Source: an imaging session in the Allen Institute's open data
# A slow inhibitory ensemble in the visual cortex of a stop-and-go mouse

Sixteen minutes into this recording, a mouse that had been running most of the time stopped for three minutes. Most inhibitory neurons in its primary visual cortex quietened, as they did at ordinary pauses. But 39 cells, nearly all within 200 µm of the surface, climbed to more than four times their usual calcium signal and stayed there until the mouse had set off again. Pauses of a few seconds had no such effect. The same cells rose together, more briefly, many times during the session, repeatedly after longer stops in which the mouse kept touching the water spout.

Inhibition in this patch of cortex thus ran on three time scales. Images shifted the balance between two sets of cells within a fraction of a second. Movement raised nearly all cells for seconds at a time. A slower state, lasting tens of seconds to minutes, lifted many cells a little and a small superficial ensemble a great deal.

## The cells and the experiment

Cortical inhibitory neurons fall into several families. Parvalbumin (PV) cells inhibit the cell bodies of excitatory neurons, and somatostatin (SST) cells inhibit their dendrites. VIP cells mainly inhibit other inhibitory cells, especially SST cells. Two less studied families, Lamp5 and Sncg, are common near the surface. Here the calcium indicator jGCaMP8s was targeted to inhibitory neurons as a whole, so any assignment of a cell to a family is a guess.

The mouse was a female aged four and a half months. Eight planes, each 400 µm across, were imaged about 11 times a second for 75 minutes. They held 415 cells, after setting aside 32 that might have appeared in two planes. Of these, 255 were "upper" cells, 50 to 198 µm deep, and 160 were "deep" cells, 254 to 314 µm deep. Activity is given as ΔF/F, the percentage by which fluorescence exceeds its baseline.

For an hour, one of eight natural images flashed for a quarter of a second every three quarters of a second, and the mouse could earn water by licking when the image changed. On 179 occasions a flash was left out. Five minutes of grey screen came before and after, and a short repeated film ended the session. The images were the protocol's second set, which at this stage a mouse has normally seen before, but far less often than its training set.

This mouse ran much and reported little. It ran for 62% of the task, at about 35 cm/s, with frequent stops of a few seconds. It reported 24 of 52 changes in the first 13 minutes of the task, which include most of the long halt, and only 9 of 249 afterwards, though the spout sensor may have missed some licks. Most of what follows therefore describes the cortex of an active animal that had largely stopped earning rewards.

## A superficial ensemble with its own time course

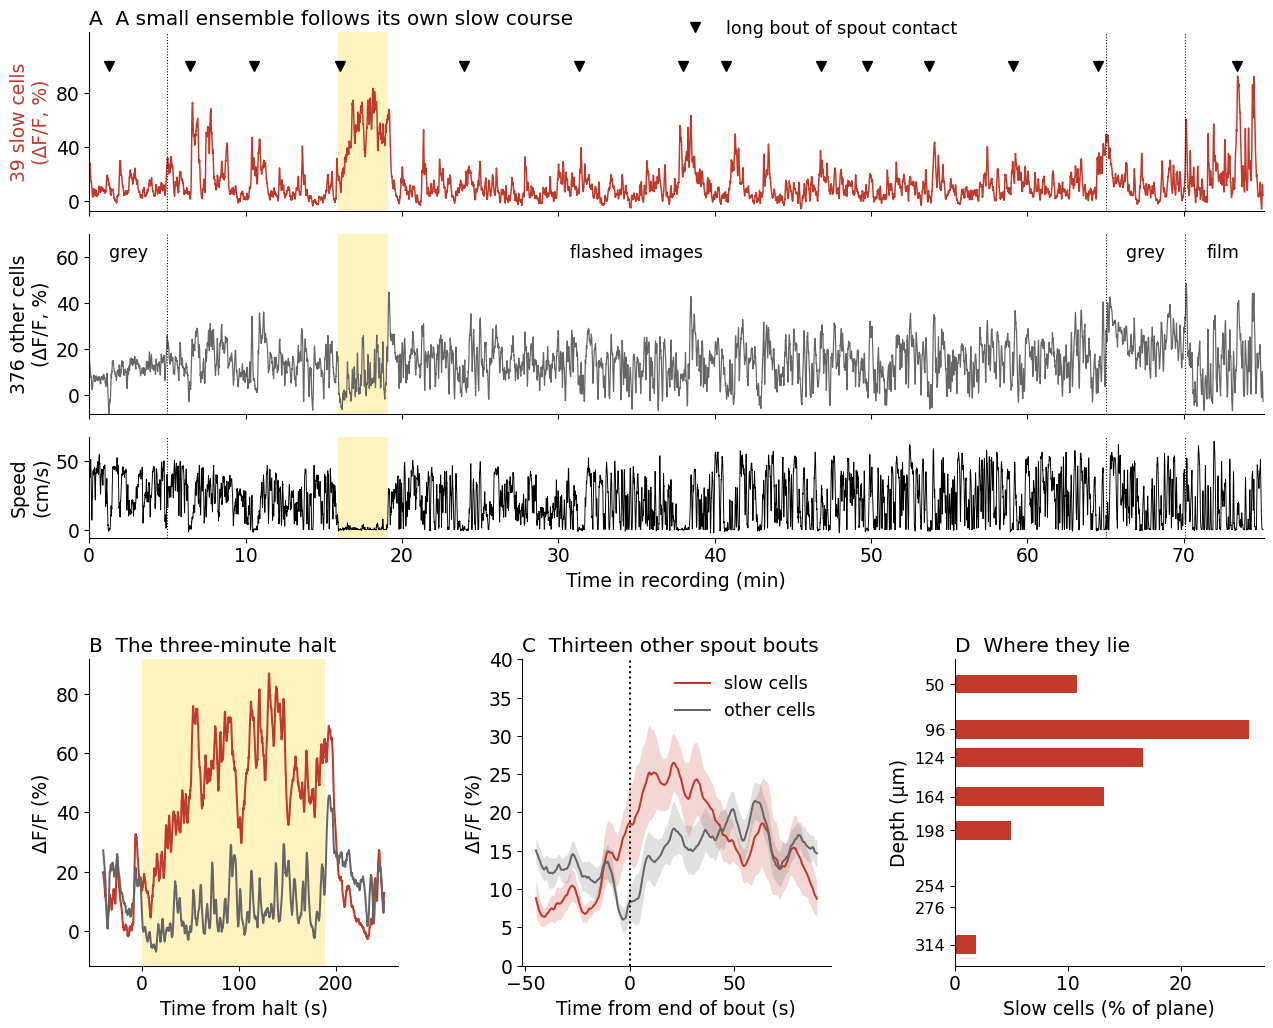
**Thirty-nine cells stayed active for minutes while the rest fell quiet.** These "slow cells" averaged 53% ΔF/F during the long halt (yellow in panels A and B), against 12% during running and 10% during ordinary pauses. The other cells fell from 19% during running to 8% in the halt. The slow cells took about 50 seconds to build up, and subsided within 20 seconds of the return to running. The mouse was not idle meanwhile: it fidgeted for a quarter of the halt and earned seven rewards.

The slow cells made up 15% of upper cells and a quarter of the cells at 96 µm, but included only one of the 160 deep cells (panel D). They were scattered among their neighbours without clustering. The group has no sharp boundary: a stricter or looser criterion gives 25 or 53 members.

The cells were picked out by the halt, so the real test is the rest of the hour. There they still fluctuated together. With the effects of running and images removed, their average pairwise correlation was 0.33. Random sets of cells from the same planes averaged 0.20, and none of a thousand such sets exceeded 0.29.

A shift of the brain under the microscope is an unlikely cause. Compared with ordinary pauses, the cell bodies brightened by a median of 12% in raw fluorescence, and by up to 82%, while the tissue around them brightened by about 3%. Their rapid fluctuations roughly doubled in variance, as expected of cells that are firing more. Few cells dimmed by a comparable amount.

**The ensemble returned after long stops with bouts of spout contact.** Fourteen times, the mouse stopped and touched the spout at least 15 times in a row, typically for about eight seconds. One of these bouts began with a reward and opened the long halt. The other 13 brought no water, and they provide a separate test (panel C). The slow cells rose after 12 of them, from a mean of 8% ΔF/F in the half minute before to 24% in the half minute after (p < 0.001 against randomly shifted times). On average, the rise began during the bout, peaked about 20 seconds after its end and faded over roughly a minute, and all 39 cells took part.

Other upper cells rose from 11% to 15% and deep cells stayed level, but the mouse ran less after the bouts, which should have lowered both. With running allowed for, slow cells gained 16 percentage points, other upper cells 8 and deep cells 4. The ensemble is thus the strongest expression of a state that reaches much of the inhibitory population and weakens with depth.

What brings on this state is unclear. Fifteen pauses without a bout left the ensemble almost unchanged, at 12% before and 14% after. But such pauses were only about half as long as the stops that contained bouts, so spout contact cannot be separated from a long stop. Rewards away from the bouts brought no lasting rise. Once active, the ensemble did not need stillness: outside the long halt, the mouse was running for 69% of the time that it was strongly active. Some peaks had no bout before them, so the bouts mark the state only imperfectly.

Any link to performance was loose. The ensemble averaged 20% before reported changes and 12% before missed ones, a difference that slow fluctuations could produce by chance (p = 0.1). It sat at 8% through a stretch in which the running mouse caught 7 of 14 changes. In the halt it was high both while the mouse caught 7 of the first 13 changes and while it missed the last six.

What the state is remains a guess. The bouts may have been grooming, with paws brushing the spout, but no video or pupil measurement was available. The slow rise and fall suggest a neuromodulator acting on cells with the right receptors. Other work shows that inhibitory subtypes in visual cortex differ systematically in their dependence on brain state and in their acetylcholine receptors (Bugeon et al., 2022, Nature). In the hippocampus, basket cells containing cholecystokinin are active at rest and quiet during running (Dudok et al., 2021, Neuron). Their cortical relatives, the Sncg cells, are candidates here, as are superficial Lamp5 and VIP subtypes. However, Bugeon and colleagues found cortical Sncg cells more active during running and suppressed by gratings, whereas most slow cells were weakly excited by images. A lasting change in the eyelid or pupil after grooming could also have altered the visual input.

## Cells for images and cells for the gaps between them

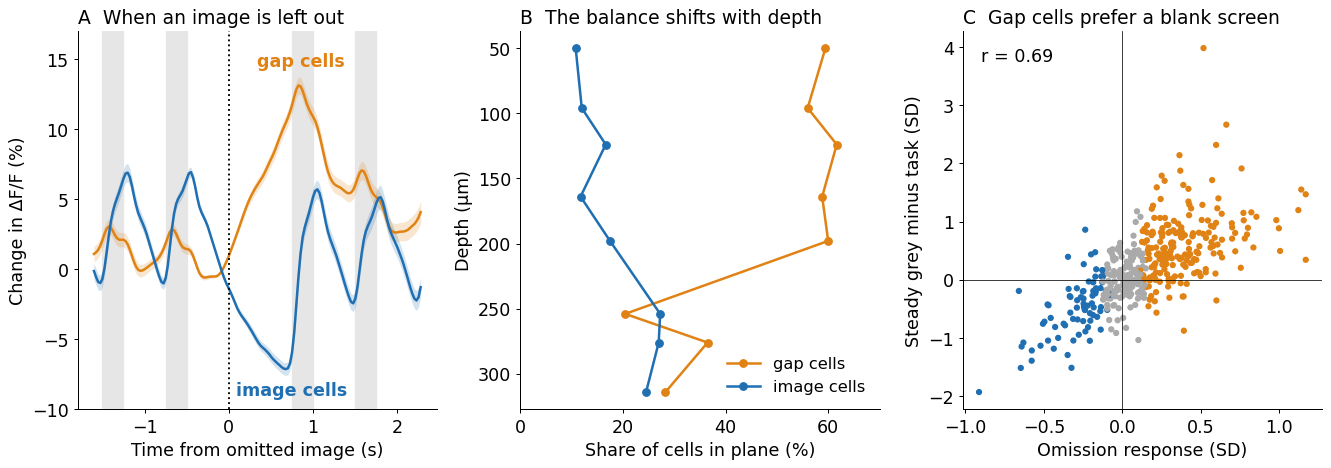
**Nearly half the cells rose when an image was left out, and they behaved like cells that prefer a blank screen.** During an omission, 198 "gap cells" (48%) climbed by an average of 10% ΔF/F, until the next image cut them off. Another 77 "image cells" (19%) fell by 7% (panel A, where grey bars mark images). Image cells answered an ordinary flash almost five times as strongly as gap cells did. Each cell's behaviour was highly repeatable: omission responses in the two halves of the task correlated at 0.92 across cells. The slow ensemble cut across this division, containing 16 gap cells and five image cells.

The balance changed between about 200 and 250 µm (panel B). Gap cells held a nearly constant share of all five upper planes, 59% overall, but only 29% of the deep planes. Image cells went the other way, from 14% to 26%.

A response to a missing image invites the reading that the cortex is signalling a broken prediction. Two observations favour something plainer. First, three quarters of gap cells were already rising at the end of every ordinary gap, and an omission let that rise continue. Second, when the flashes stopped for good, 89% of gap cells became more active. Comparing only periods of running, their mean rose from 21% to 39% ΔF/F. It was still 38% in the fifth minute of grey, long after any flash could have been expected. Across all cells, the omission response predicted the preference for steady grey (r = 0.69, panel C). It predicted the preference for the grey screen before the task just as well.

A plausible mechanism is release from inhibition: images recruit one set of inhibitory cells, which holds down the other. This may be only part of the story, since the images that drove image cells hardest did not hold gap cells lowest. VIP cells are known to ramp up during omissions of familiar images (Garrett et al., 2020, eLife), and VIP and SST cells have opposite preferences for contrast (Millman et al., 2020, eLife). Gap cells probably include many VIP cells, and image cells many SST and PV cells. Garrett and colleagues saw little ramping with novel images, so the circuit here seems to treat the second image set as familiar. An added contribution from expectation cannot be excluded.

## Movement outweighs vision

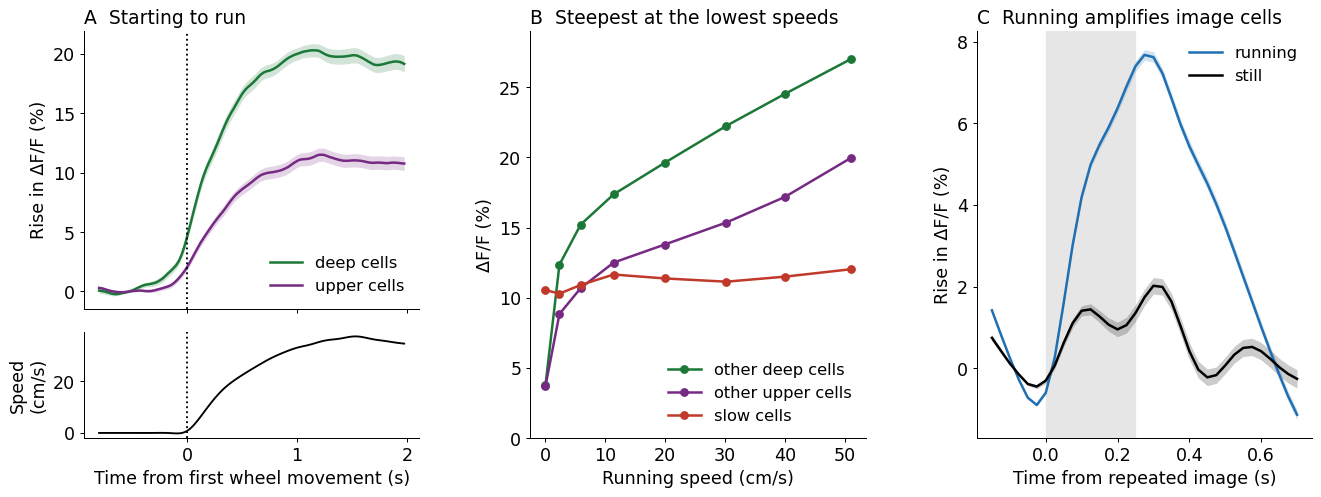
**Most cells rose with movement, and some began just before the wheel turned.** Running raised the activity of 359 cells (87%) and lowered that of only 16. The population mean tripled, from 6% to 19% ΔF/F. Movement predicted a median of 12% of a cell's variance in held-out stretches of the task, while images, changes and omissions together predicted 3%. Movement was the better predictor in 77% of cells. Its hold was strongest in deep cells, where it explained 23% of the variance, against 8% in upper cells.

Across 165 starts from rest, a quarter of the cells were already rising in the last tenth of a second before the wheel had moved by a third of a millimetre (panel A), or an eighth with the glow of surrounding tissue subtracted in full. The population had by then made 14% of its eventual rise. It reached half its peak after about 0.2 seconds, whereas speed took 0.4 seconds. The lead is only about one imaging frame, and changes in posture could precede the wheel, so it does not prove that these cells anticipate action.

Very little movement was needed. Speeds of 1 to 4 cm/s, mostly fleeting moments around starts and stops, came with a third of the whole increase between rest and the fastest running (panel B). Sixteen brief fidgets, which typically shifted the wheel by about a centimetre, evoked 85% as much activity in their first second as real starts did. The slow cells were again the exception: they gave a small transient at starts, but their level was flat across speeds.

The pattern suggests a fast input announcing that movement has begun, with a weaker component that grows with speed. Running is known to excite VIP, SST and PV cells alike during visual stimulation (Pakan et al., 2016, eLife). Acetylcholine is often proposed as the cause, but cholinergic axons in visual cortex were found to lag running onset by about half a second (Yogesh and Keller, 2024, eLife). The earliest rise here may instead be driven by motor or thalamic input. Arousal and movement cannot be separated in this session.

**Running quadrupled the response of image cells to a repeated image.** Their response was 6.3% ΔF/F during running and 1.5% during stillness, and the difference had this sign in 75 of the 77 cells (panel C). Their response to a changed image grew by a similar amount but only doubled, from 5.4% to 10.9%. In the still mouse, then, repeats recruited these cells weakly, and changes stood out proportionally more. The ramp of the gap cells survived stillness largely intact.

Movement probably brings image cells, and the excitatory cells that feed them, closer to threshold, which would help a weak, adapted input proportionally more than a strong one. A wider pupil or the indicator's nonlinearity could account for part of the gain.

Image identity survived stillness, mainly in the cells' sustained levels of activity. These levels identified which of the eight images was on the screen for 90% of flashes during stillness and 95% during running, and did about as well in the grey gap before a repeat. The rise evoked by a single flash was much less informative, at 36% during stillness and 68% during running.

## What the images leave behind

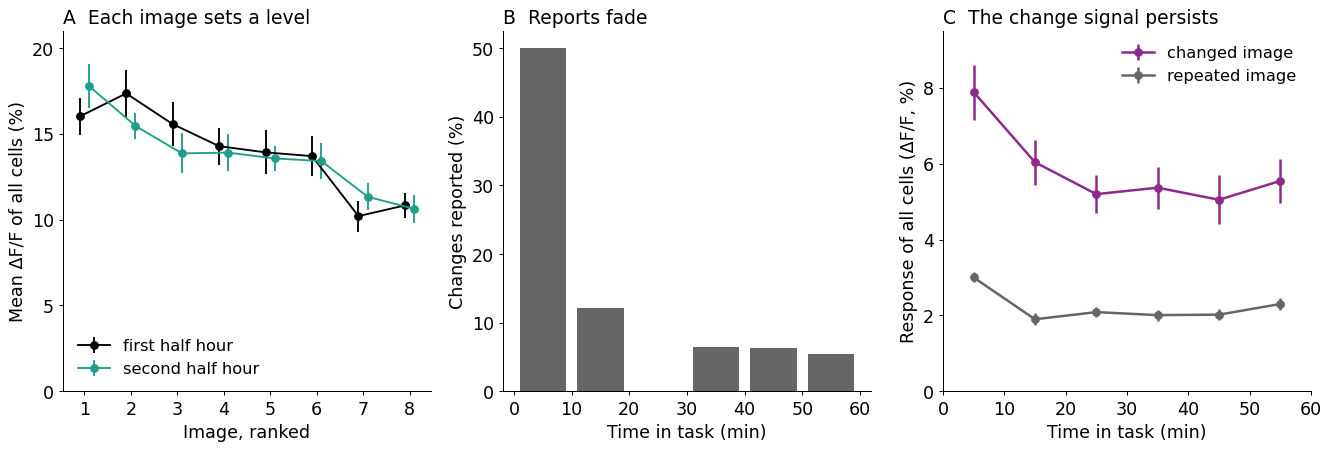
**Each image set its own level of inhibitory activity, and preferences held for the hour.** Two thirds of the cells (281) distinguished among the images, but their preferences were far from evenly spread. Just two of the eight images were the favourites of 65% of these cells. Two others produced the lowest sustained activity in 67% of all cells. With running accounted for, the population mean ranged from 11% to 17% ΔF/F depending on which image was repeating (panel A). The differences persisted through the grey gaps and recurred in both halves of the task.

Among 201 cells that were selective in the middle of the task, response profiles in the first and last 20 minutes correlated at a median of 0.74. Interleaved samples of the same periods gave 0.79, and pairs of different cells gave 0.26. The single best image stayed the same in only 55% of cells, but interleaved samples did no better (54%), so the switches reflect noise and near ties more than drift. A readout of image identity learned in the first 20 minutes was 92% correct in the last 20, where chance is 12.5%.

The shared bias fits the established view that many inhibitory cells pool input from nearby excitatory neurons. All these cells lay in one narrow column and viewed roughly the same part of each picture. The favoured images probably placed effective contrast there, though the pictures were not available to check.

**The change signal outlasted the mouse's reports.** A changed image evoked a larger response than the same image repeated in 69% of cells, or 44% with the surrounding glow subtracted in full. The population response was 5.8% ΔF/F against 2.2%, and the excess was gone by the next flash. Both responses shrank by about 30% after the first ten minutes, then held steady (panels B and C). The 240 changes that went unreported after minute 13 still evoked 5.5%, against 2.1% for repeats. Adaptation of the inputs to the repeated image could explain the difference, and the mouse's failure to respond probably arose beyond this circuit.

The population said little about whether the mouse was about to lick, though there were only 24 hits and 28 misses to compare in the first 13 minutes. Mean activity before a change did not distinguish them. The response to the change was larger on hits, 8.4% against 6.0%, but the difference was unreliable once image, running and time were allowed for (p = 0.24). On hits made while running, the mouse had halved its speed about 0.2 seconds after the change, well before the typical lick at 0.57 seconds. Activity just before a lick therefore already overlaps with movement.

## Cells that hardly respond to the screen

With thousands of flashes to average, few cells proved blind. All but one had some detectable response during the task, and all but 22 did so with the surrounding glow subtracted in full. Yet for 64 cells (15%) the screen explained less than 1% of the variance. These tended to be dim, but they were not silent: 53 were modulated by running, and 16 belonged to the slow ensemble.

Cells that look idle when judged by their visual responses can thus be strongly active in a state that the experiment never set out to produce. The slow ensemble rests on one long episode and 13 shorter ones in a single mouse. Whether it is a distinct cell type, and what it does to the excitatory neurons around it, would take molecular identification of these cells and a view of the animal's face.

